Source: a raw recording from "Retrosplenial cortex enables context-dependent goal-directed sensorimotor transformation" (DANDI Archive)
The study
Thirsty head-fixed mice learn to lick for water within 1 s of a 3 ms single-whisker deflection, but only during one of two background noises, alternating every 20 trials; licking after a 10 ms tone is always rewarded. The authors ask how context changes cortical activity between sensation and movement.

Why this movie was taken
One of many sessions imaging the cortex during the task; this excerpt was not chosen for its content. Awake mouse PB175, left dorsal cortex, widefield through the cleared skull; single cells not resolved. jRGECO1a (line inferred): brighter means more population calcium, though blood volume also alters brightness. One dF/F panel, black -1.8% to white +9.5%, relative to each pixel's 25th percentile; no haemodynamic, motion or bleaching correction applied here. 200 frames, 0-29.85 s, 15 raw frames (100 Hz) averaged each, so fast sequences blur. Pixels 27.8 µm; enlarged 2x. Anterior right, lateral up, midline along bottom; top right corner is outside the brain and can flicker. Approximate positions (x from left, y from top, %): whisker S1 (36,42), whisker S2 (34,26), auditory (26,18), tongue/jaw S1 (61,41), tongue/jaw M1 (74,52), anterolateral motor (80,66), whisker M1/M2 (70,81), retrosplenial (43,90). Brown noise (whisker not rewarded): 2.9 s whisker, first lick ~3.3 s, no water; 12.3 s tone, first lick ~12.6 s, water; 21.7 s whisker, no lick response. Other movements not listed.

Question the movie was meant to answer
Does cortical signal change around each stimulus and lick, where and when, and do trials differ?

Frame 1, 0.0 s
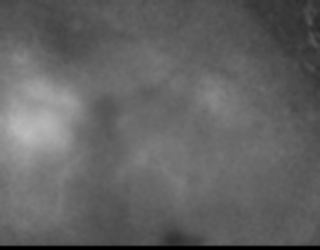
The left dorsal cortex of an awake, thirsty mouse works here as a network that can turn a brief touch or sound into licking. Thalamic input drives sensory areas. Whisker S1 and S2 are linked to each other and to whisker motor cortex, while anterolateral and tongue-jaw motor areas help plan and drive licks; auditory cortex handles the tone. Excited neurons fire and take in calcium, so jRGECO1a brightens with the summed activity of cell bodies and neuropil, though uncorrected blood volume also contributes. The experiment asks where context acts between touch and movement: in this brown noise a whisker deflection earns nothing, whereas licking to a tone earns water.

The cortex is now about 3 s before the first whisker stimulus, and it is not silent. Posterior cortex, behind whisker S1 and probably including visual areas, holds a broad active patch at roughly 6% above baseline, with a weaker focus beside tongue/jaw S1. Whisker S1 is comparatively dim, and frontal motor areas show only a moderate, diffuse signal. With no listed event, the posterior activity is probably spontaneous or tied to arousal, vision or unlisted movement; one frame cannot separate these from slow vascular change. Later responses must stand out against this uneven background.

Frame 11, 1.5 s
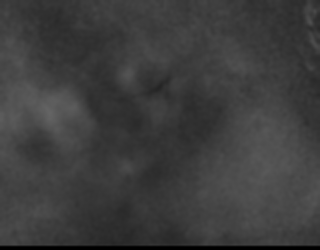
The cortex is settling from a spell of spontaneous activity into a quieter state before the first stimulus. The posterior patch strengthens briefly to about 7% at 0.3 s, concentrating at its anterior edge, then weakens unevenly to about 2% by 1.5 s. Signal falls across most other areas too, suggesting a shared influence such as waning arousal or an ending movement, though neither is shown.

Areas do not simply dim together. Around 1.1-1.2 s, cortex around whisker S2 and just anterior to it brightens modestly while a focus near retrosplenial cortex drops to the display floor; both largely reverse by 1.5 s. Such speed probably favours shifting synaptic drive and firing over blood volume alone, which usually changes more slowly, but brain motion remains possible. Tongue/jaw and anterolateral motor cortex keep a weak, diffuse signal. With no listed stimulus or lick, these fluctuations show that 1-2% changes after the deflection will need cautious interpretation.

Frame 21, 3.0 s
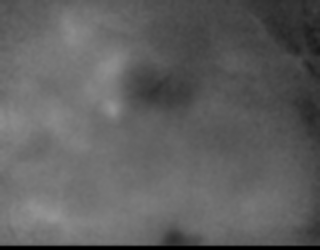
Whisker input has probably just reached cortex, and activity is spreading far beyond the touch areas before the mouse licks. By 3.0 s, about 0.1 s after the deflection and before the first lick at ~3.3 s, compact foci stand out at whisker S1 and S2. They reach roughly 4%, against about 1% before, as expected if thalamic input and S1-S2 connections excite both areas. Averaging hides which came first.

Auditory, posterior medial and whisker motor cortex brighten too, while tongue/jaw and anterolateral motor areas rise more diffusely. This could reflect touch spreading through cortex, arousal, whisking or preparation for the unrewarded lick. Cortex between whisker S1 and tongue/jaw S1 stays near baseline, perhaps through local inhibition, but vessels or brain motion could also create this gap.

Before the touch, spontaneous activity kept shifting: lateral cortex around tongue/jaw S1 brightened at 1.8-2.0 s, cortex near S2 at 2.2 s, and a small focus anterior to whisker S1 at 2.7 s. The post-touch rise is far broader than these.

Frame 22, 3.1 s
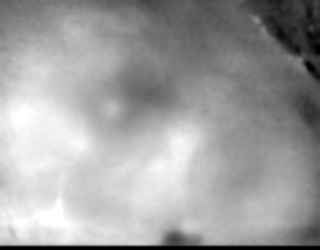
The response to the whisker has become a near-global cortical activation, now dominated by areas outside the touch pathway. Just before or around the first lick at ~3.3 s, cortex behind whisker S1 climbs within one frame from about 3% to 8-9%, and part of the posterior medial cortex reaches the display ceiling. A separate oblique band brightens between whisker S1 and tongue/jaw S1, toward the midline, probably in limb or trunk sensorimotor cortex.

Whisker S1 remains a small focus but is now dimmer than these regions, and S2 has lost its distinct peak. Tongue/jaw and anterolateral motor cortex rise only to roughly 5%, so lick preparation alone explains the pattern poorly. Arousal and unlisted whisking or body movement probably recruit the rest, as movement does in other mice.

The sharp posterior medial edges may be vessel borders, and brightening along the brain's edge suggests some motion, but neither readily explains the whole rise.

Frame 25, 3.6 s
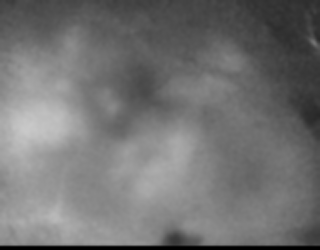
The broad activation is fading while a more local one, probably linked to licking, emerges within it. Around the first lick at ~3.3 s, cortex at and just lateral to tongue/jaw S1 brightens into a band, with a second focus farther anterior and lateral. Both become clearer by 3.5 s as their surroundings dim, then weaken to about 4% by 3.6 s. This timing fits touch and muscle feedback from the moving tongue and jaw, possibly mixed with motor commands; their neighbours' decline makes global brightening a poor explanation.

Tongue/jaw M1 and anterolateral motor cortex form no comparable focus and fall to roughly 3%. Posterior cortex and the oblique band remain strongest, at about 7% and 5-6%, while whisker S1 keeps a small focus. Firing may already have dropped further, because jRGECO1a calcium signals decay over hundreds of milliseconds. Withheld water need not explain the decline, which begins near the first lick. Changes along the anterior brain edge suggest motion and are unsafe to read as activity.

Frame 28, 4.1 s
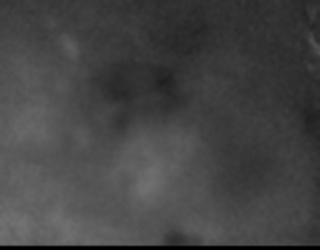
The broad activation is collapsing, and its parts shut down on different schedules. Posterior cortex falls steadily from about 7% to 2-3%, while the foci around tongue/jaw S1 fade from about 4% to near 1%. This suggests that any lick-related drive there is waning, although later licks are not listed. Whisker S1 loses its last small focus by 4.1 s, and nearby cortex approaches 0%.

The oblique band behaves differently: it dips at 3.8 s, sharpens back to about 5-6% at 3.9 s as its surroundings dim, then drops to about 3%. This local rebound points to a fresh, brief input, probably from limb or trunk movement, rather than slow indicator decay from the touch. The final drop is fast for jRGECO1a, so blood volume or motion may contribute. A small focus beside auditory cortex also fades slowly, perhaps from lingering activity or a vessel edge.

Tongue/jaw M1 and anterolateral motor cortex reach roughly 1%, showing no sustained motor activity after this unrewarded lick.

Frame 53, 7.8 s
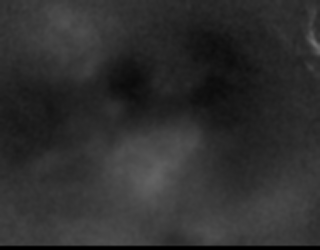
The cortex has left the task response and drifts through spontaneous states, with no stimulus listed. By 4.7 s the oblique band has faded into a low background. Foci between whisker S1 and S2 then flicker at about 2% (5.3 and 5.9 s), and mouth-related cortex dips to the display floor for one frame at 5.6 s before recovering by 5.7 s.

A longer drop follows in the same territory. It begins along the lateral edge of the anterior cortex at 6.5 s, just after an arc from S2 toward tongue/jaw S1 had brightened. From 6.9 to 7.4 s a broad area from just anterior to whisker S1 through tongue/jaw S1 sits at the display floor, reaching anterolateral motor cortex. A strip behind whisker S1 rises to about 2.5-3% at the same time, so this is not uniform dimming. Lost drive or local inhibition is possible. Orofacial cortex is suppressed when mice withhold licking after a whisker cue [PMC8285666], but no cue is listed here, and blood volume may deepen the trough.

Recovery is abrupt. As the trough lifts at 7.5 s, auditory cortex reaches nearly 3% without a tone, and the oblique band peaks near 3.5% at 7.7 s. By 7.8 s the band is down to about 2.5% and posterior cortex to about -0.5%. The band's return with no listed touch or lick supports a distinct limb or trunk network, perhaps driven by unlisted movement.

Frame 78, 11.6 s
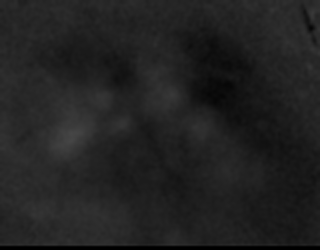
Spontaneous activity passes between cortical areas during this wait, then sinks to a low, patchy state about 0.7 s before the tone. At 9.0 s, separate foci flank tongue/jaw S1, one toward whisker S1 and one at its medial edge, alongside a posterior patch. By 9.6 s the two foci are lost and posterior medial cortex leads, at about 2%.

Mouth-related cortex then reverses its earlier trough: by 10.4 s tongue/jaw S1 and the cortex lateral to it reach about 2-3%, then fall to near the floor by 11.6 s. This swing with no listed event argues against sustained lick restraint; unlisted mouth movement or spontaneous drive is possible, and slow blood-volume oscillation could contribute. The medial focus returns at 10.9 s and persists weakly, suggesting a recurring local circuit, or a fixed vessel pattern.

Auditory cortex and S2 are also low, near -0.5 to -1%, so tone responses will start from a depressed baseline.

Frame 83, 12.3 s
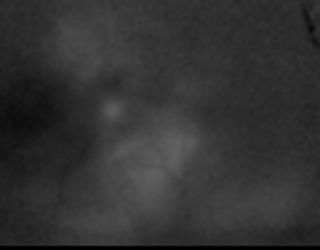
The lateral cortex is already becoming active as the tone arrives, so the first trace of sound input is hard to isolate. At 12.2 s, just before the listed tone, whisker S1, S2 and auditory cortex all rise by 1-2% from a low state. At 12.3 s auditory cortex reaches about 1.3% and stands out as a rounded patch, but only about 0.4% above its surroundings, whereas it had matched them at 12.2 s. That small local gain may be the beginning of thalamic sound input; most of the climb from about -0.8% at 12.0 s belongs to the broader rise.

The oblique band cannot be a tone response: it brightens abruptly by 11.8 s, about half a second before the sound, and reaches about 2%. A focus also appears just anterior to whisker S1 at 12.0 s, spreads back toward it, and leaves a compact focus in whisker S1 at 12.3 s, with whisker motor cortex modestly raised from 12.2 s. No deflection is listed, so spontaneous whisking with limb or trunk movement could engage these circuits.

Posterior cortex instead stays near -1%. The mouth-cortex trough had filled by 11.7 s, yet no lick-related focus has appeared.

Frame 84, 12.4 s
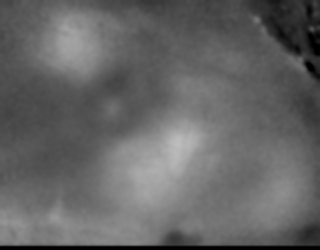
The tone now drives auditory cortex strongly, and within the same 0.15 s a wider network is recruited before the first lick at ~12.6 s. Auditory cortex climbs from about 1.5% to 5% as one rounded territory, clearly above its surroundings, as expected for thalamic sound input. Whisker S1 keeps only a faint focus that rises no more than its surroundings, and S2 forms no peak, so the sensory entry point clearly differs from the whisker trial.

Beyond it the trials converge: the oblique band jumps from about 2% to 6%, and medial cortex including retrosplenial brightens to about 4%. This shared pattern probably reflects arousal and body movement, here amplifying activity that preceded the tone. Posterior cortex reaches only about 2%, far below its rise after the first touch. A new frontal focus, anterior and medial to anterolateral motor cortex, reaches about 4% and could reflect action preparation. Tongue/jaw areas rise only diffusely, to about 3%. Abrupt changes along the anterior brain edge indicate motion, making weak frontal rises less certain.

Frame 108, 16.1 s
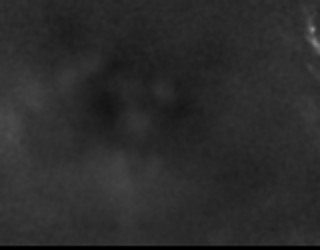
The mouse licks and earns water, and its mouth cortex joins the response at once, before activity narrows to a probable limb or trunk network. At 12.6-12.8 s, around the first lick, foci just lateral to tongue/jaw S1 and farther anterior-lateral climb to about 6-7% and hold there until 13.2 s. They recur where the earlier unrewarded lick evoked them, supporting lick-related activity; because they rise with the lick, motor drive and feedback cannot be separated. The auditory peak merges into its surroundings. Posterior cortex reaches only about 3%, against about 9% around the first lick, so that strong posterior response does not come with licking itself.

By 13.7 s mouth and frontal cortex fall to about 2%. The oblique band splits: its arm halves to about 4%, while the posterior-medial end rises from about 6% at 13.1 s to nearly 8% at 13.4 s and holds until 13.7 s. This probably marks continued or separate body movement. A smaller focus persists between auditory cortex and S2.

Whisker cortex sinks to about -0.5% by 14.2 s, possibly through reduced drive or increased blood absorption. Weaker rebounds of 2-3% follow in auditory and limb-trunk cortex around 15 s, but vessel-like branching lines also stand out, so blood or a small shift contributes. Mouth cortex stays at only 1-2% until 15.3 s, and most areas are near 0% by 16.1 s; later licks are unlisted.

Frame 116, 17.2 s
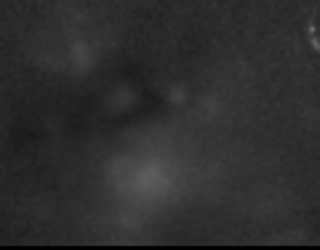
Mouth cortex becomes active on its own, then the activity gives way to a probable limb or trunk site, with no listed stimulus or lick. A focus appears at the anterior side of tongue/jaw S1 by 16.5 s, reaches about 3% and spreads laterally by 16.8 s, then fades to near 1% by 17.1 s. Nearly 4 s after the rewarded lick, it could reflect a late lick, swallowing or other mouth movement, or spontaneous drive.

Meanwhile posterior medial cortex, bordering retrosplenial cortex, sinks to the display floor at 16.6 s and largely recovers by 17.1 s. This opposite, brief swing is unlike a uniform blood-volume change, though vessels or motion may contribute. The oblique band brightens weakly alongside mouth cortex and fades, before a separate focus at its medial end reaches about 2.5% at 17.2 s.

Auditory cortex also brightens to roughly 2% at 17.1 s without a tone, so its small rises alone cannot identify sound input.

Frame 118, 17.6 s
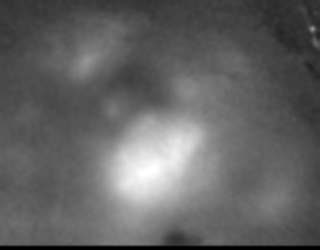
The mouse has probably made an unlisted limb or trunk movement, driving the core of the oblique band as strongly as either stimulus had. From the medial focus, at about 2.5% at 17.2 s, activity rises to 6-7% at 17.4 s and the display ceiling at 17.6 s, filling the band toward tongue/jaw S1 with a sharp anterior border. The arm reaches about 8%, slightly less than after the first touch. In mouse cortex the band roughly matches hindlimb and forelimb somatosensory maps [PMC10097678], so feedback from the moving body and motor drive could both contribute. Simultaneous shifts along the anterior brain edge fit movement, but a shift alone would hardly make this coherent, growing patch.

The rest of cortex rises about 2% by 17.4 s, then gains less than 1% while the band keeps climbing, suggesting a shared arousal component plus local drive. Smaller foci appear between auditory cortex and S2, in whisker S1, beside tongue/jaw S1 at about 4%, and in the frontal site seen after the tone. Neither the frontal site nor the mouth site is therefore specific to listed licks or reward, weakening the frontal site's reading as lick preparation.

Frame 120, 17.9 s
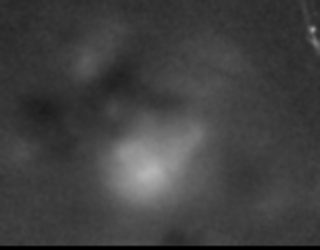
The limb-trunk activation is ending, and its parts separate as they decline. At 17.7 s the posterior-medial core is still at the display ceiling while the arm reaching toward tongue/jaw S1 is already dimming, leaving a rounded patch joined to a narrow arm. By 17.9 s the core falls to about 6% and the arm to about 4%. The arm sits near the mapped forelimb area and the core near the hindlimb area [PMC10097678], so forelimb drive may have ended first. The core loses more than a third in 0.15 s, faster than the roughly 0.4 s half-decay of jRGECO1a in visual cortex cells after a stimulus ends [PMC4846379]. Firing must have dropped sharply, and rising blood absorption or motion may steepen the fall. The driving bout probably lasted only a few hundred milliseconds.

The shared component ends sooner: most other cortex is near 1%, and the foci at the frontal site and beside tongue/jaw S1 have nearly gone. Cortex behind whisker S1 drops abruptly from about 2% to near 0% by 17.7 s, while the core stays high. Local inhibition or lost drive could explain this, although motion or blood volume may contribute.

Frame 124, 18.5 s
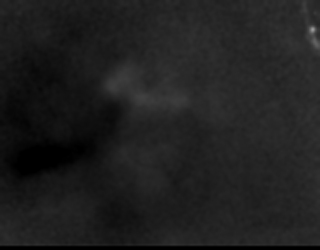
The limb-trunk activation has ended, and the cortex is moving into a low state without holding activity after the presumed movement. The core falls from about 6% at 17.9 s to 3.5%, under 2% and finally near 0% by 18.5 s, losing the arm first. This roughly proportional loss suggests that firing had largely stopped and calcium was being cleared, with rising blood volume perhaps speeding the dimming. The auditory-S2 focus is lost by 18.1 s.

Posterior cortex does more than relax. A trough reaches the floor near retrosplenial cortex at 18.1 s, then recovers there while a more lateral trough, probably in visual territory, deepens. Shifting loss of drive or inhibition could explain this; both troughs lie outside the core, so blood drawn to the core alone would not.

Meanwhile cortex between whisker S1 and S2, and a strip toward tongue/jaw S1, rises to about 1%. These sites were dim gaps at 17.9 s, so weak rebound is possible, but vessels or motion could produce the reversal.

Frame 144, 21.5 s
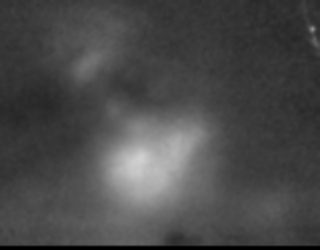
The probable limb-trunk network fires again before the touch, so the last whisker stimulus will reach a cortex that is already active. From near 0% at 21.0 s, the band begins to rise at 21.1 s and passes 3% at 21.3 s. By 21.5 s, about 0.2 s before the deflection, its posterior-medial core is near 7% and the arm toward tongue/jaw S1 near 5-6%. The core and arm seen at 17.6 s recur, along with foci between auditory cortex and S2, faintly in whisker S1 and at the frontal site. This repetition supports a recurring movement-linked circuit, though the movement itself is not shown. Posterior cortex stays near 0.5% and tongue/jaw cortex at 1-2%, so a shared arousal rise alone explains it poorly.

Before this, the whole cortex sank to its lowest level, averaging about -0.8% at 18.6-18.9 s. Small spontaneous swings then passed between areas: an arc between whisker S1 and S2 and a posterior patch reached about 1.5-2% at 19.5-19.7 s, medial cortex followed at 20.0 s, and most cortex was low again by 20.2 s. None clearly foreshadows the surge.

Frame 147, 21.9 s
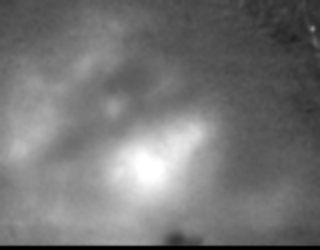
The whisker touch has probably entered a cortex already busy with the limb-trunk network, and a second, posterior activation joins it. By 21.8 s, about 0.1 s after the deflection, whisker S1 sharpens from a faint spot into a compact focus near 4-5%, consistent with thalamic touch input. S2 forms no separate peak, unlike the first whisker trial; the nearby focus between auditory cortex and S2 predates the touch and blurs into its surroundings.

Posterior cortex, probably visual areas, climbs from near 0% at 21.5 s to about 5-6% at 21.8 s, then nearly levels off. A weak rise at 21.6 s may precede the touch, though averaging blurs that order. The limb-trunk core roughly plateaus at 21.6-21.8 s, then reaches the display ceiling at 21.9 s as most areas brighten, suggesting renewed movement or arousal.

Tongue/jaw and anterolateral motor cortex rise only diffusely, to about 2-3%. This fits the absent lick, but one trial with a different starting state cannot isolate context.

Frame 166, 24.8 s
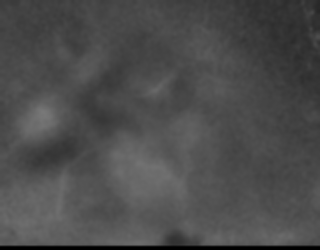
Posterior cortex, probably visual areas, surges after the touch, while the limb-trunk network stays active far longer than in its earlier bouts. The posterior patch jumps from about 6% to the display ceiling at 22.2 s, about 0.5 s after the deflection, and stays there at 22.4 s. Auditory cortex and the site between it and S2 join at about 5-6%, and the whisker S1 focus dissolves into this wider brightening. So late a peak outside the touch pathway suggests arousal, movement or visual input rather than direct whisker drive. The broad response, without a listed lick, also shows that such activation need not accompany licking. Posterior cortex falls to about 4% by 23.4 s, rebounds to about 8% at 24.0-24.2 s, then dims to a smaller focus.

The limb-trunk core holds at roughly 6-9% through 24.3 s, too long for indicator decay alone, so firing probably continued with a prolonged body movement. Its arm drops below 4% by 22.5 s, partly recovers to over 5% at 23.3 s, and weakens again; the core is down to about 3% by 24.8 s.

Cortex between whisker S1 and tongue/jaw S1 sinks to near 0% by 23.4 s, perhaps through inhibition or blood absorption. Mouth and anterolateral motor cortex form no strong lick focus; tongue/jaw S1 reaches only about 3% during the posterior rebound.

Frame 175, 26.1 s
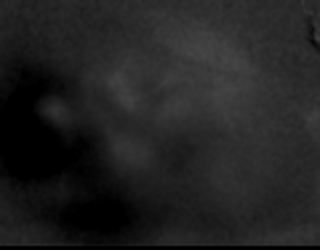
The cortex is leaving its prolonged active bout and dropping into a low state, and posterior cortex shuts off abruptly. The limb-trunk core falls to about 2% by 24.9 s, lingers near 1.5-2% until 25.5 s and reaches about 0% by 26.0 s. This is much slower than its collapse after 17.7 s, so weak drive or a slow blood-volume change probably persists beyond calcium clearance. Probable visual cortex stays at roughly 1-3%, with a compact focus near 2.5% until 25.8 s, then most of it reaches the display floor by 26.1 s, sparing only the remnant of that focus. A second trough forms near retrosplenial cortex. Similar paired troughs followed the 17.6 s bout, so they may be a recurring aftermath of arousal or movement, through a synchronous pause in firing or inhibition. A loss of over 2.5% in 0.3 s is fast for blood volume alone, though blood or motion may deepen the troughs.

Meanwhile a focus at the anterior side of tongue/jaw S1 persists near 2% from 24.9 to 25.7 s, standing out as its surroundings dim, then fades. It lies where mouth cortex brightened at 16.8 s. Occurring over 3 s after the touch, it probably reflects unlisted mouth movement or spontaneous drive. Small foci flank whisker S1 at 25.8 s with no listed touch.

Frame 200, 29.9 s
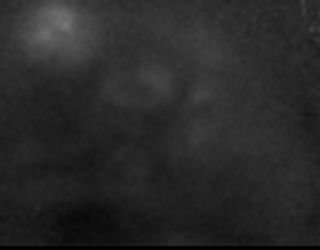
Between trials, the cortex drifts through weak spontaneous states in which networks take turns. The posterior trough largely lifts at 26.3 s, returns more narrowly at 26.4 s, and the limb-trunk core rises to nearly 4% at 26.6 s as the retrosplenial trough fills. Auditory cortex and the frontal site brighten weakly with it. The pattern then flips: a focus of nearly 3% appears anterior to whisker S2 at 27.0 s, and by 27.3 s activity of 1-2% spans lateral cortex. Posterior medial cortex returns to the floor and the core sinks to about -1.5%. This state lasts until about 28.5 s, so it may be an alternation between networks rather than only an aftermath of movement; blood volume could contribute to so slow a trough.

Within it, whisker S1 brightens slightly, to about 1% at 28.2 s, without a listed touch, and a focus at the anterior side of tongue/jaw S1 reaches about 3% at 28.4 s without a listed lick.

The core and frontal site are active together at 29.1 s, at nearly 3% and 2%, as most areas rise. Both fade by 29.4 s. A patch at auditory cortex then reaches about 3% at 29.7-29.9 s with no listed tone, probably spontaneous drive or an unlisted sound.

Across this excerpt, stimulus responses began in different sensory areas, and mouth cortex brightened around both reported licks. Strong movement-like activity and single trials leave the effect of context unresolved.

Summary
Sensory cortex receives touch or sound through the thalamus and passes it to wider networks that also follow movement and arousal; jRGECO1a reports their summed calcium. Over 30 s, the cortex kept switching among active networks, even without listed events.

At 3.0 s whisker input probably lit whisker S1 and S2. By 3.1 s activity was nearly global, and foci beside tongue/jaw S1 stood out around the unrewarded lick (~3.3-3.5 s) before fading by 4.1 s. The tone raised auditory cortex to about 5% by 12.4 s, and the mouth foci returned at 12.6-13.2 s, beginning around the rewarded lick.

A probable limb-trunk network fired strongly at 17.6 s with no listed event, was spent by 18.5 s, and fired again from 21.1 s, before the last touch. Whisker S1 then sharpened at 21.8 s, posterior cortex peaked at 22.2-22.4 s, and the limb-trunk core stayed active until about 24.5 s. Weak spontaneous activity followed to 29.9 s.

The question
Partly. Signal rose around all three stimuli: whisker S1 and S2 at 3.0 s, auditory cortex clearly at 12.4 s, and whisker S1 without a distinct S2 peak at 21.8 s. Mouth foci near tongue/jaw S1 reached about 6-7% around both listed licks; after the unanswered touch the same site reached only about 2.6%, no more than its surroundings. It also reached 4% at 17.6 s without a listed lick, so it is not proof of licking.

Elsewhere the trials differed. Posterior cortex rose to about 9% after the first touch and at least 9.5% after the last, but only about 3% after the tone. Broad activation therefore occurred without a listed lick. Starting states differed too: limb-trunk activity preceded the tone (11.8 s) and the last touch (21.1-21.5 s), and lateral cortex was rising just before the tone. Averaging hides the sensory-to-motor order, and blood volume and motion are uncorrected. A mouse with a calcium-insensitive marker, filmed in the same way, swung by 1-1.5% between frames without compact cortical foci, so weak changes here are uncertain but strong focal ones are probably calcium. With one trial of each kind and one noise, context cannot be tested.

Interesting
1. A limb-trunk band fired at 17.6 s with no listed event, its core as strong as after the first touch or the tone. Its core and arm lie near mapped hindlimb and forelimb areas [PMC10097678] and recurred together, sometimes with a frontal focus, suggesting a movement-linked circuit. Confidence is moderate. Paw and body video aligned to imaging, plus limb mapping in this mouse, would test it.

2. Deep troughs came and went. Mouth cortex sat at the floor at 6.9-7.4 s; retrosplenial and probable visual cortex dropped after active bouts (18.1-18.5 and 26.1 s); and a medial trough at 27.2-28.5 s accompanied lateral activity. They could reflect a pause in firing or alternation between networks. Confidence is low to moderate, because blood volume may deepen them. Haemodynamic correction and electrode recordings would separate firing from blood.

3. Sensory and mouth areas brightened without listed events: auditory cortex at 7.5 and 29.9 s, tongue/jaw S1 at 16.8, 25.6 and 28.4 s, and whisker S1 weakly at 28.2 s. These could be unlisted movements or sounds, or spontaneous drive. The 3% events are fairly clear, the weaker ones less so, and their cause is uncertain. Whisker and jaw video, a microphone and many more quiet periods would show whether they predict later responses.

